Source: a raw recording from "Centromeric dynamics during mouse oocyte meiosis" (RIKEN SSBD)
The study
Confocal time-lapses of mouse oocytes in meiosis, on SUMO, PIAS ligases, Sgo2 and PP2A at centromeres, and on centromeric cohesion.

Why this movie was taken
It is one of several recordings of oocytes expressing mNeonGreen-PIAS(dn)-Rec8f-CENP-C, a dominant-negative PIAS tethered to kinetochores through what is, by its name, a cleavable Rec8 fragment. A companion set uses a fragment named non-cleavable (nc), so the two sets can be compared. Left panel: fluorescence, a maximum projection of 10 planes 2.6 µm apart; green is mNeonGreen on the fusion, magenta is H2B-mCherry (chromosomes). Depth is lost and objects at different heights can overlap. Right panel: transmitted light, middle plane only. 0.119 µm per pixel, field 30 µm. 161 frames, about 5.86 min apart, 0 to 937.1 min; no stimulus is stated and the stage at the first frame is not recorded. Nineteen frames are missing and black. Whole-field jumps are probably the microscope re-centring. Images are smoothed, gamma 0.8, with one fixed contrast per channel, so a weak channel may show mostly background; bleaching is uncorrected.
Question the movie was meant to answer (inferred from the record): where and when is the green fusion signal seen relative to the chromosomes, and how do the chromosomes' arrangement and position change over the recording?

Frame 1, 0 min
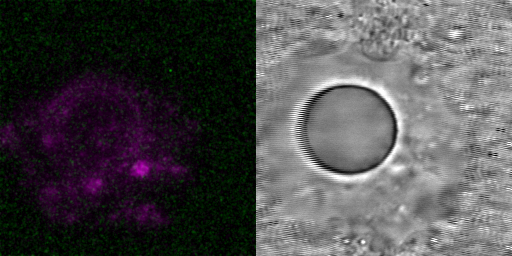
This mouse oocyte is still in prophase I, its chromatin enclosed in an intact germinal vesicle. The nucleolus forms the smooth sphere, about 10 µm across, within finer-textured nucleoplasm, and H2B-mCherry traces a faint chromatin shell around it. Brighter H2B patches beside and away from the nucleolus are probably clustered pericentromeric heterochromatin; no individual condensed bivalents can be resolved.

In normal mouse meiosis, the nuclear envelope breaks down, chromosomes condense and a spindle aligns the bivalents. Separase then cleaves Rec8 cohesin along the arms to separate homologues, while Sgo2-PP2A protects centromeric Rec8, keeping sister chromatids together until anaphase II. PIAS ligases promote SUMO attachment.

The fusion should use CENP-C to bring dominant-negative PIAS to kinetochores, presumably disturbing local SUMOylation. If separase cuts the Rec8 linker, mNeonGreen-PIAS(dn) should leave at anaphase I; the non-cleavable version should stay. The movie can therefore test when the fusion occupies centromeres and how the chromosomes behave meanwhile.

At present, mNeonGreen shows no foci on the H2B patches, and the nucleus is dimmer than the cytoplasm around it. The fusion is therefore not detectably concentrated at centromeres, and any already made is probably mostly cytoplasmic, although autofluorescence could give the same faint contrast. Its absence from centromeres is not established.

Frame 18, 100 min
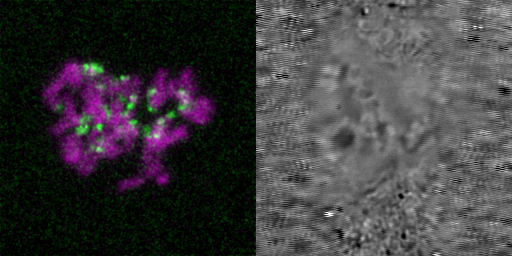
The oocyte has resumed meiosis and broken down its germinal vesicle between 82 and 88 min. Until 76 min the nucleolus stays large and the nuclear boundary intact. At 82 min the nucleolus has shrunk and wrinkled inside a still visible outline, and the H2B-mCherry chromatin has drawn into brighter strands. By 88 min the outline and large nucleolus are gone, leaving a small dark body that may be a remnant. Rising CDK1 activity probably drives this condensation, nucleolar disassembly and envelope breakdown. At 100 min the chromosomes form a crowded, irregular cluster with no metaphase plate, consistent with early prometaphase.

mNeonGreen-PIAS(dn) first gathers into faint foci on the chromosomes at 88 min, then brightens several-fold by 100 min, some foci lying at chromosome edges or ends, as expected for centromeres of mouse telocentric chromosomes. An onset within about 6 min of breakdown suggests that the fusion already existed and was kept out of the nucleus, which until then was dimmer in mNeonGreen than the cytoplasm, or was unable to bind; synthesis beginning just then seems less likely. If the linker is cleavable, these foci show it is still largely intact.

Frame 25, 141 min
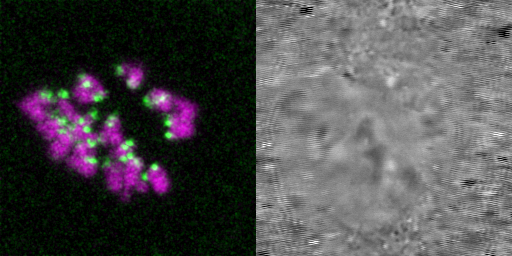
The oocyte is in prometaphase I, and its chromosomes are shortening and rearranging around an open centre. The tangled H2B-mCherry strands of 100 min become compact, separate bodies by 111 to 135 min, probably individual bivalents, although crowding prevents a full count. By 135 min they form a broken ring, which at 141 min is longer and uneven, with most chromosomes on one side. No metaphase plate has formed.

mNeonGreen-PIAS(dn) sharpens into brighter, discrete foci, many at chromosome ends facing the chromosome-free centre while arms point outward. In normal mouse oocytes, microtubules assembling in the middle push chromosomes outward into a belt with kinetochores turned inward. That probably explains this arrangement, though no spindle is labelled and the projection hides depth. Brighter foci may reflect continued loading or tighter centromere packing. Their persistence shows no general release of the fusion.

The small dark body persists at 111 min but is absent from the imaged plane by 135 min, so it either dissolved or moved.

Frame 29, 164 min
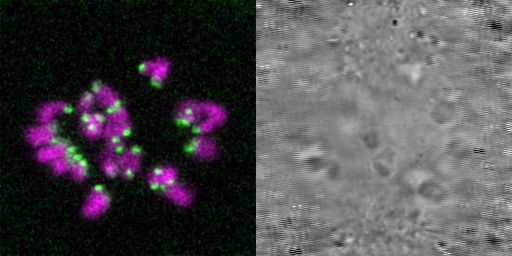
The bivalents are spreading apart into a wider, looser prometaphase arrangement. The crowded side of the 141 min ring opens from about 152 min, and by 164 min many H2B-mCherry bodies stand separately, with the whole set a few micrometres broader in both directions. The outermost ones form an incomplete belt, still with most mNeonGreen-PIAS(dn) foci turned inward, clearest as a row along one group. This fits continued outward pushing of arms by a growing, unlabelled microtubule mass.

A second group lies inside the belt, its foci pointing in several directions. Several rounded outlines in transmitted light match chromosomes there, so at least some probably lie near the middle plane rather than only above or below it. They may be changing attachments or crossing the spindle.

One outlying bivalent shows two foci at separate corners, probably its homologous centromeres, without obvious stretching between opposite poles. No plate has formed, and the foci remain bright, so the fusion is still held at centromeres with no sign of anaphase.

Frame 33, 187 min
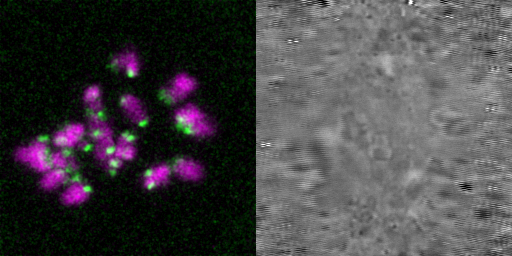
The bivalents are still in prometaphase I, and the inner group is now loosening into individual bivalents. By 176 min one has begun to draw away from that group, and at 187 min it stands alone as an elongated body with an mNeonGreen-PIAS(dn) focus at each end. A compact neighbour carries foci on opposite sides at 176 min, though at 187 min overlap obscures which foci belong to it. Homologous centromeres facing opposite ways could mean that some inner bivalents are starting to bi-orient, but without labelled microtubules this is a guess.

Most outer bivalents keep their foci toward the interior, so the belt persists, although the left-hand group loses its neat row and is joined by a neighbour. The set is not yet gathering into a plate.

On the outlying bivalent, the two foci alternate in brightness from frame to frame, probably because it rocks through the widely spaced planes rather than losing and regaining protein. The fusion stays at centromeres, and no homologue separation is visible.

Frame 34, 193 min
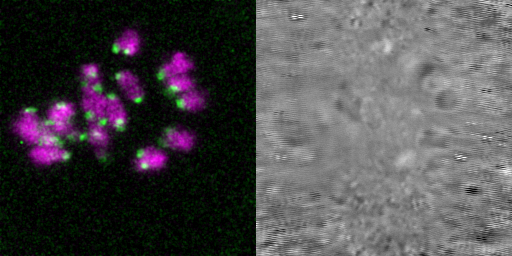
Some inner bivalents are turning onto a similar axis, which strengthens the earlier guess that they are starting to bi-orient. The compact inner bivalent now appears elongated and lies roughly parallel to the isolated one, with mNeonGreen-PIAS(dn) foci at opposite ends. The isolated bivalent keeps its orientation and a focus spacing of about 3.5 µm, so it is not visibly stretching further. Opposing pulls from two forming spindle poles would explain this alignment, although the spindle is unlabelled and overlap leaves some focus pairings uncertain.

Along one side of the belt, two H2B-mCherry bodies now resolve as three, each with its foci inward. This is more likely overlapping bivalents sliding apart than homologues separating, since nothing else suggests anaphase. The other outer bivalents mostly stay put relative to one another, so belt and inner group coexist without a plate. The fusion remains concentrated at centromeres, with no general release.

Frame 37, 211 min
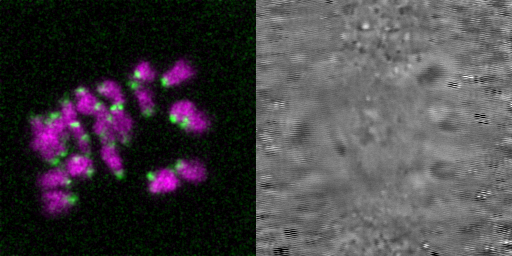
The inner bivalents are falling into a common orientation, further supporting the idea that bipolar forces are starting to act on them. A third elongated bivalent now resolves below the pair seen at 193 min, with mNeonGreen-PIAS(dn) foci at opposite ends from 199 min, one weak at 205 min. It keeps nearly the same tilt to 211 min, when a slender body beside it also lies roughly parallel. Focus spacing along the clearer bivalents stays near 3 to 4 µm, so sustained stretching is not evident.

Orientation is still mixed. One rounded bivalent at the edge of this group shows two neighbouring foci on its inner side from 199 min, and probably still at 211 min, so it does not look bi-oriented. The crowded side of the belt is also loosening, with bivalents separating at its lower end, while the outlying bivalent draws close to the isolated one.

The belt's interior remains partly open, no plate has formed, and the fusion stays at centromeres. In normal mouse oocytes, too, bi-orientation takes hours of attachment correction.

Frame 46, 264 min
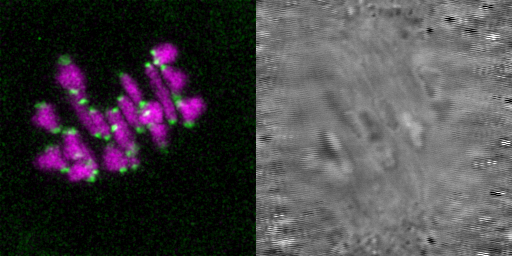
The bivalents have come under opposing pulls and are being drawn into a broad, uneven metaphase-like band, so bi-orientation is now well supported. The belt's open interior closes between 211 and 234 min, when most central bivalents lie parallel with mNeonGreen-PIAS(dn) foci at opposite ends. Stretching, not evident before, now is: clear focus pairs span about 4.5 µm or more at 234 min, and one very slender bivalent reaches about 7 µm at 264 min. Kinetochore fibres probably pull homologous centromeres apart while arm cohesion resists.

Congression is incomplete. At 228 min a hooked chromosome projects from the band; at 234 min a straight, tapering strand with a focus at its tip lies there, probably the same one pulled taut. At 264 min another bivalent sits poleward of the rest. Some bivalent ends show two foci, either separated sister centromeres or overlapping neighbours. Foci remain bright and no homologues have clearly separated, so anaphase has not begun.

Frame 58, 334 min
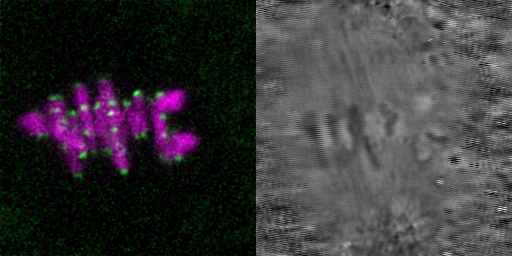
The oocyte is holding its bivalents under bipolar tension in metaphase I while congression continues. The bivalent lying poleward of the rest remains there at 275 min, then moves into the band between 287 and 299 min. A slender bivalent end still reaches poleward at 310 min but no longer stands out by 322 min. Opposing kinetochore forces probably drive these shifts, yet the plate stays staggered at 334 min.

The spindle also appears to turn as a unit: the bivalents and the fine parallel striations in transmitted light, probably microtubule bundles with granular cytoplasm beyond them, become more nearly aligned with the vertical together. Whole-oocyte rotation could do the same.

At the spindle's edges, bulky chromosome arms project outward while their mNeonGreen-PIAS(dn) foci face inward. One edge forms a C, probably overlapping bivalents joined by a thin, stretched one. The fusion remains at centromeres and no homologue sets separate, so anaphase I has not begun.

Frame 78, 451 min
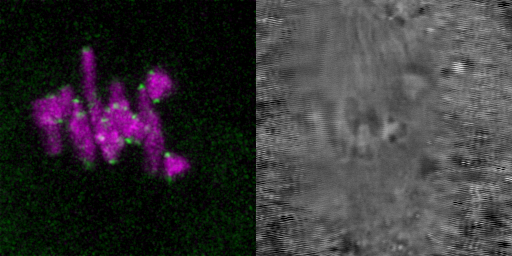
The oocyte remains in metaphase I about six hours after envelope breakdown, and its plate has become less ordered rather than tighter. By 346 min two elongated bivalents project poleward; one stays out, and from 387 to 433 min a gap separates it from the band, with a second, rounded bivalent briefly out beside it at 387 min. The long one has an mNeonGreen-PIAS(dn) focus at each end at 375 and 410 min and spans about 5.5 to 6.5 µm, so it is probably an intact, bi-oriented bivalent pulled off-centre, not a freed homologue. By 439 min it touches the band again.

The C-shaped edge resolves into a slender bivalent and two bulky ones, as suspected. The bulky pair drift apart toward opposite poles, yet each keeps foci about 3 µm apart along the spindle axis, arguing against homologue separation.

Unequal or still-correcting kinetochore attachments could cause this scatter. Tethered PIAS(dn) may contribute, but no untethered control is available.

Fusion foci remain at centromeres but have slowly dimmed, to a little over half their prometaphase brightness, while H2B-mCherry has hardly changed. Oocytes carrying the non-cleavable linker dim at least as much at this stage, so the loss is probably bleaching or exchange of the fusion rather than separase cleavage.

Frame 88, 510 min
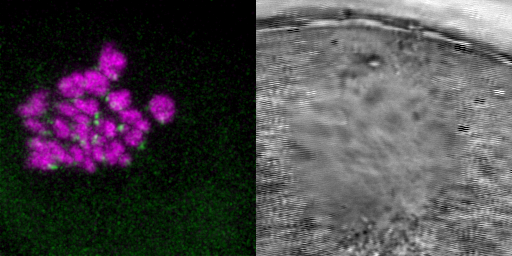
The oocyte first tightens its metaphase I plate, then loses the side-on bivalent pattern within 12 minutes. The long bivalent reaching poleward is drawn into the band by 492 min, and one bulky bivalent comes level with it; its partner nearer the cell surface stays uncongressed. The cell surface meanwhile comes within about 12 µm of the plate's centre and, in projection, about 3 µm of that outlying bivalent, fitting actin-driven spindle migration, though oocyte rolling could contribute.

At 510 min the chromosomes instead form a broad patch of compact bodies, with mNeonGreen-PIAS(dn) foci mostly inside it and about as many as before. The spindle has probably tilted, so stretched bivalents are viewed more nearly end-on. The long parallel striations give way to short oblique ones in a rounded clear zone, and the two outlying bivalents remain single bodies.

Early anaphase I, with separase cutting the linker, is the main alternative, since about seven hours after envelope breakdown is a plausible time. However, the foci show no sudden drop beyond their slow dimming, and no two sets are moving apart. Separation along the viewing axis would be hidden, so it cannot be excluded, but nothing here supports homologue separation or fusion release.

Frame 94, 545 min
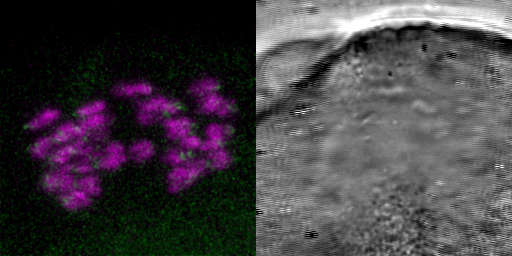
The oocyte has entered anaphase I, its homologous chromosomes now pulled into two sets. From 515 to 533 min elongated bivalents reappeared, many with mNeonGreen-PIAS(dn) foci at opposite ends, but lying roughly parallel to the cell surface, about 60° from their direction at 498 to 504 min. The 510 min pattern was therefore a metaphase spindle swinging round, not anaphase; the set stays about 14 µm wide, so its view is still oblique. By 545 min two H2B-mCherry groups lie about 13 µm apart along this new axis, so the split took at most 12 minutes, more than seven hours after envelope breakdown. Separase has presumably cleaved arm cohesin, letting kinetochore fibres part the homologues; tethered PIAS(dn) has not prevented this.

One rounded chromosome lies between the sets and another reaches into the gap, perhaps lagging, although segregation is still under way.

Weak foci remain, several toward the outer, poleward faces, so the fusion is not fully released. They are clearly dimmer than at 533 min, but H2B-mCherry dims too, and non-cleavable oocytes show a similar dip as they enter anaphase. The dip alone therefore cannot be read as cleavage.

The cell surface now dips sharply beside one set, perhaps early cortical contraction; no polar body is established.

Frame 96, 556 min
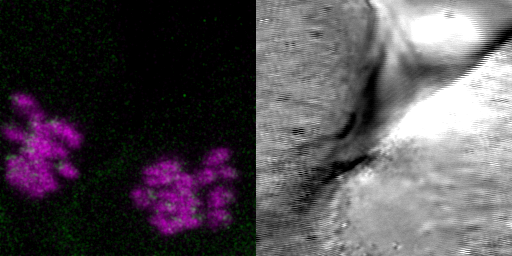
The oocyte is moving from anaphase I into late anaphase and has begun to divide its cytoplasm. Its H2B-mCherry sets now stand nearly 18 µm apart, up from about 13 µm. By 551 min the chromosome between them had cleared the gap, so it was probably a late mover that joined a set, most likely the one with a body protruding inward.

In transmitted light, a dark infolding appears at the cell surface by 551 min; at 556 min a deep cleft separates two rounded cell regions, its tip pointing between the sets. This is probably an actomyosin furrow starting polar-body extrusion, and it supports the earlier guess of cortical contraction. Separation is not yet visibly complete, and which side becomes the polar body is unclear.

One set is compacting, while the other keeps a loose outer subgroup; early sister separation cannot be judged from this.

mNeonGreen-PIAS(dn) foci remain weak but visible on both sets. Some fusion therefore persists after homologues part, suggesting incomplete linker cleavage or incomplete loss of the cleaved product.

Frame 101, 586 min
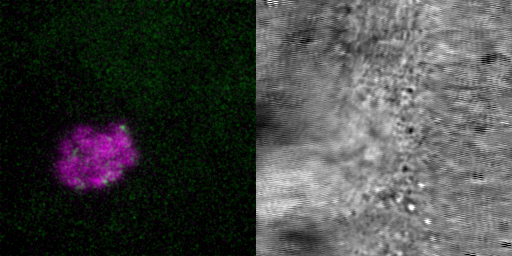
The oocyte is finishing the first meiotic division and gathering one homologue set into a single compact mass. After 562 min the partner set is out of view, so further separation cannot be measured. The remaining set's loose outer subgroup draws inward between 556 and 568 min. Two chromosomes still project from one side until 580 min; by 586 min the mass is smoother, about 9.5 by 8 µm, down from roughly 12 by 10 µm. Collapse of anaphase spindle forces probably brings the chromosomes together, although a tilt could add to the shortening.

At 562 min the cleft is deep and part of it is still visible at 568 min, but it then leaves the field, so completion of cytokinesis is not shown. Granular cytoplasm extends widely beside this set, suggesting it is the oocyte's, with the other bound for the polar body.

mNeonGreen-PIAS(dn) remains as sparse, weak foci, some at the tips of projecting chromosomes at 574 to 580 min and mostly near the mass's edge at 586 min. They are only about half as bright as in the last metaphase I frames, although H2B-mCherry is nearly back to its metaphase level by 586 min, so depth alone is unlikely to explain it. Residual fusion nevertheless persists about 40 minutes after homologues parted, which argues against complete loss at anaphase I.

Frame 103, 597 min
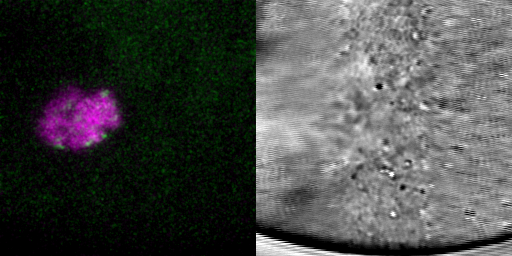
The oocyte is holding its retained homologue set as a condensed clump between the two divisions, and the gathering of chromosomes has largely stopped. The H2B-mCherry mass stays close to 10 by 7.5 µm, with a shallow notch and a denser side, so it has neither tightened further nor spread into a metaphase II plate. No smooth, nucleus-like outline forms. In normal mouse oocytes, CDK1 activity recovers without an interphase, keeping chromosomes condensed while a second spindle assembles; that may be under way here, unlabelled.

mNeonGreen-PIAS(dn) persists as several discrete foci, mostly along the mass's edge, with one protruding at 592 min, probably a centromere at a chromosome end. Their brightness holds steady from 586 min, with no sign of reloading. In two non-cleavable oocytes, foci at this clump stage are instead brighter than just before anaphase, keeping pace with H2B-mCherry, so their halving here supports partial separase cleavage of the linker.

By 597 min a broad, smooth cell boundary enters view about 11 µm from the chromosomes. Its curvature suits a whole oocyte better than a small polar body, supporting the earlier assignment of this set.

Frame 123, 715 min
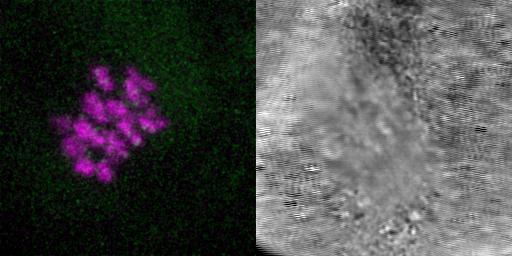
The oocyte has entered meiosis II directly, opening its condensed clump into individual chromosomes. The clump, still compact at 615 min, becomes a hollow ring by 638 min, and by 656 min separate H2B-mCherry bodies scatter across about 15 by 20 µm. They gather again by 674 to 697 min, and at 715 min many stand apart, several sharing a diagonal tilt. Microtubules probably push chromosomes outward and then capture them, much as in prometaphase I. A smooth zone that excludes granules, oval by 715 min, probably marks the second spindle. No narrow metaphase II plate is evident, though tilt could hide one.

A separate H2B mass at the field edge at 674 min, about 20 µm away, is probably the polar body's set.

mNeonGreen-PIAS(dn) foci, still discrete at 615 min, are scarcely detectable at 638 to 656 min, when H2B is also dimmer; faint spots are visible on several chromosomes by 715 min. Depth changes could explain this, so neither release nor reloading is established. Overlap prevents distinguishing paired sisters from prematurely separated chromatids.

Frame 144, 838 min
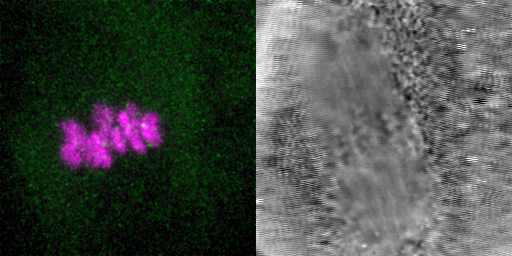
The oocyte has built a bipolar second spindle and drawn its scattered chromosomes into a broad metaphase II plate. The H2B-mCherry set narrows from a patch about 14 µm across at 715 min to an oblique band by 756 min. At 838 min it is about 12 µm long, and roughly 5 to 6 µm thick locally. Fine striations, clear from 773 min, run through smooth zones on both sides of the band, confirming the earlier spindle guess. Plate and striations then turn together, so the whole spindle, or the oocyte, is rotating.

Congression remains imperfect: chromosomes project poleward at 773 and 797 min and are largely drawn in by 838 min, though the plate is still staggered. Alignment suggests that many sisters are still paired and under opposing pulls, but overlap could hide single chromatids. No anaphase II is visible; mouse eggs normally arrest here.

mNeonGreen-PIAS(dn) shows only sparse, weak spots, some at projecting chromosome ends. They have less than half the brightness of late metaphase I foci, although H2B-mCherry is now brighter than it was then. Non-cleavable oocytes keep more of their late metaphase I signal in metaphase II, so partial cleavage at anaphase I fits. The much larger fall from prometaphase I began hours earlier and also occurs without a cleavable linker, so it cannot be credited to separase.

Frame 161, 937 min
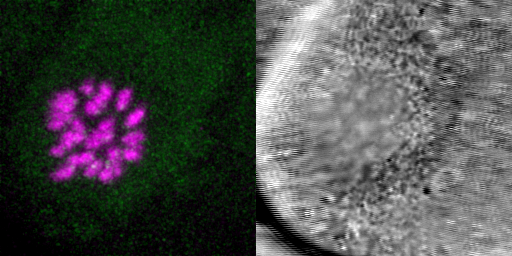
The oocyte remains in metaphase II, and its spindle has most likely swung until its axis points nearly along the line of view. The side-on plate loosens at 855 to 873 min as slender H2B-mCherry arms project poleward, then becomes a rounded patch by 890 min. At 937 min this patch is about 12 µm across both ways, matching the plate's earlier length, as expected for a disc seen face-on. Long striations give way to a rounded, granule-free zone, as in the metaphase I tilt around 510 min.

Real scattering is the main alternative, and brief broadening to about 14 µm at 902 min may include some. No two sets move apart, although anaphase II along the viewing axis would be hidden. The bodies number roughly 20, favouring paired sisters over 40 loose chromatids, but overlap prevents a firm count.

mNeonGreen-PIAS(dn) shows only a few faint specks, no brighter than at 838 min, against a cytoplasmic haze that has grown since the first division. Fusion thus stays low at centromeres through metaphase II, with no reloading despite the haze. Compared with non-cleavable oocytes this is consistent with partial separase cleavage at anaphase I, but the difference is modest and rests on few oocytes.

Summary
This oocyte passes through two meiotic stages on one set of chromosomes, using cohesin to hold partners together against spindle pulling. It starts in prophase I with an intact germinal vesicle, which breaks down between 82 and 88 min; mNeonGreen-PIAS(dn) foci appear on the condensing chromosomes at 88 min and brighten until about 111 to 135 min. Bivalents form a prometaphase belt by 135 to 187 min, centromeres mostly inward, then come under bipolar tension by 234 to 264 min. A staggered metaphase I plate persists until at least 533 min, with some bivalents well off it, and its spindle swings round near the cell surface after 504 min. By 545 min homologues have separated, presumably by separase cutting arm cohesin, and a cleft deepens by 556 min; its completion is not seen. The retained set clumps (586 to 615 min), reopens without visible nuclear reformation, and forms a metaphase II plate on a striated spindle by 838 min. At 937 min that plate is probably viewed face-on. Fusion foci are brightest in prometaphase I, lose about 60% by the end of metaphase I, and fall by about half again around anaphase I.

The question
The movie answers this partly. Chromosome arrangement is clear: enclosed chromatin (0 min), belt (187), stretched bivalents (451), separating sets (545 to 556), clump (586) and probable metaphase II disc (937). Fusion location is clear in meiosis I: no foci at 0 min, inward-facing foci at 187 min and foci at opposite ends of bivalents at 451 min. Its loss has two parts. The slow dimming through metaphase I, with H2B-mCherry steady, is at least as strong in two non-cleavable oocytes, so it is probably bleaching or exchange. The halving between 533 and 586 min leaves H2B nearly unchanged, and relative to H2B the non-cleavable foci do not fall at that stage, whereas a second cleavable oocyte falls similarly. This supports partial linker cleavage around anaphase I, with some fusion remaining. The numbers are small, the signals are display-scaled, and any effect of PIAS(dn) still needs an untethered or inactive comparison.

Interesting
1. Fusion foci appear within about 6 min of envelope breakdown and fill in over about 25 min or more. The nucleus is dimmer in mNeonGreen than the cytoplasm beforehand, and other oocytes also load only around or after breakdown, at different clock times. A pre-existing pool kept from centromeres is therefore likely; I am fairly sure. Blocking breakdown with a CDK1 inhibitor, or blocking translation just beforehand, would separate access from synthesis.

2. Anaphase I begins although bivalents stretch to about 7 µm and some lie far off the plate. The checkpoint responds only weakly to a few misaligned chromosomes in mouse oocytes [PMC3898714], or PIAS(dn) may weaken cohesion or attachment correction. The disorder is clear, its cause a guess. Non-cleavable oocytes also carry PIAS(dn) and show off-plate bivalents, so they cannot decide this. Compare stretch and congression with an inactive tethered control, and image Mad2 and cold-stable microtubules.

3. Diffuse mNeonGreen haze in the cytoplasm around the chromosomes more than doubles between late metaphase I and metaphase II, while centromeres stay nearly bare. Haze also rises in the non-cleavable oocytes, so cleaved PIAS(dn) is not needed to explain it; new protein, autofluorescence or a change in depth could, and my confidence in any one is low. Measure raw intensities against uninjected oocytes, and blot for cleavage fragments.

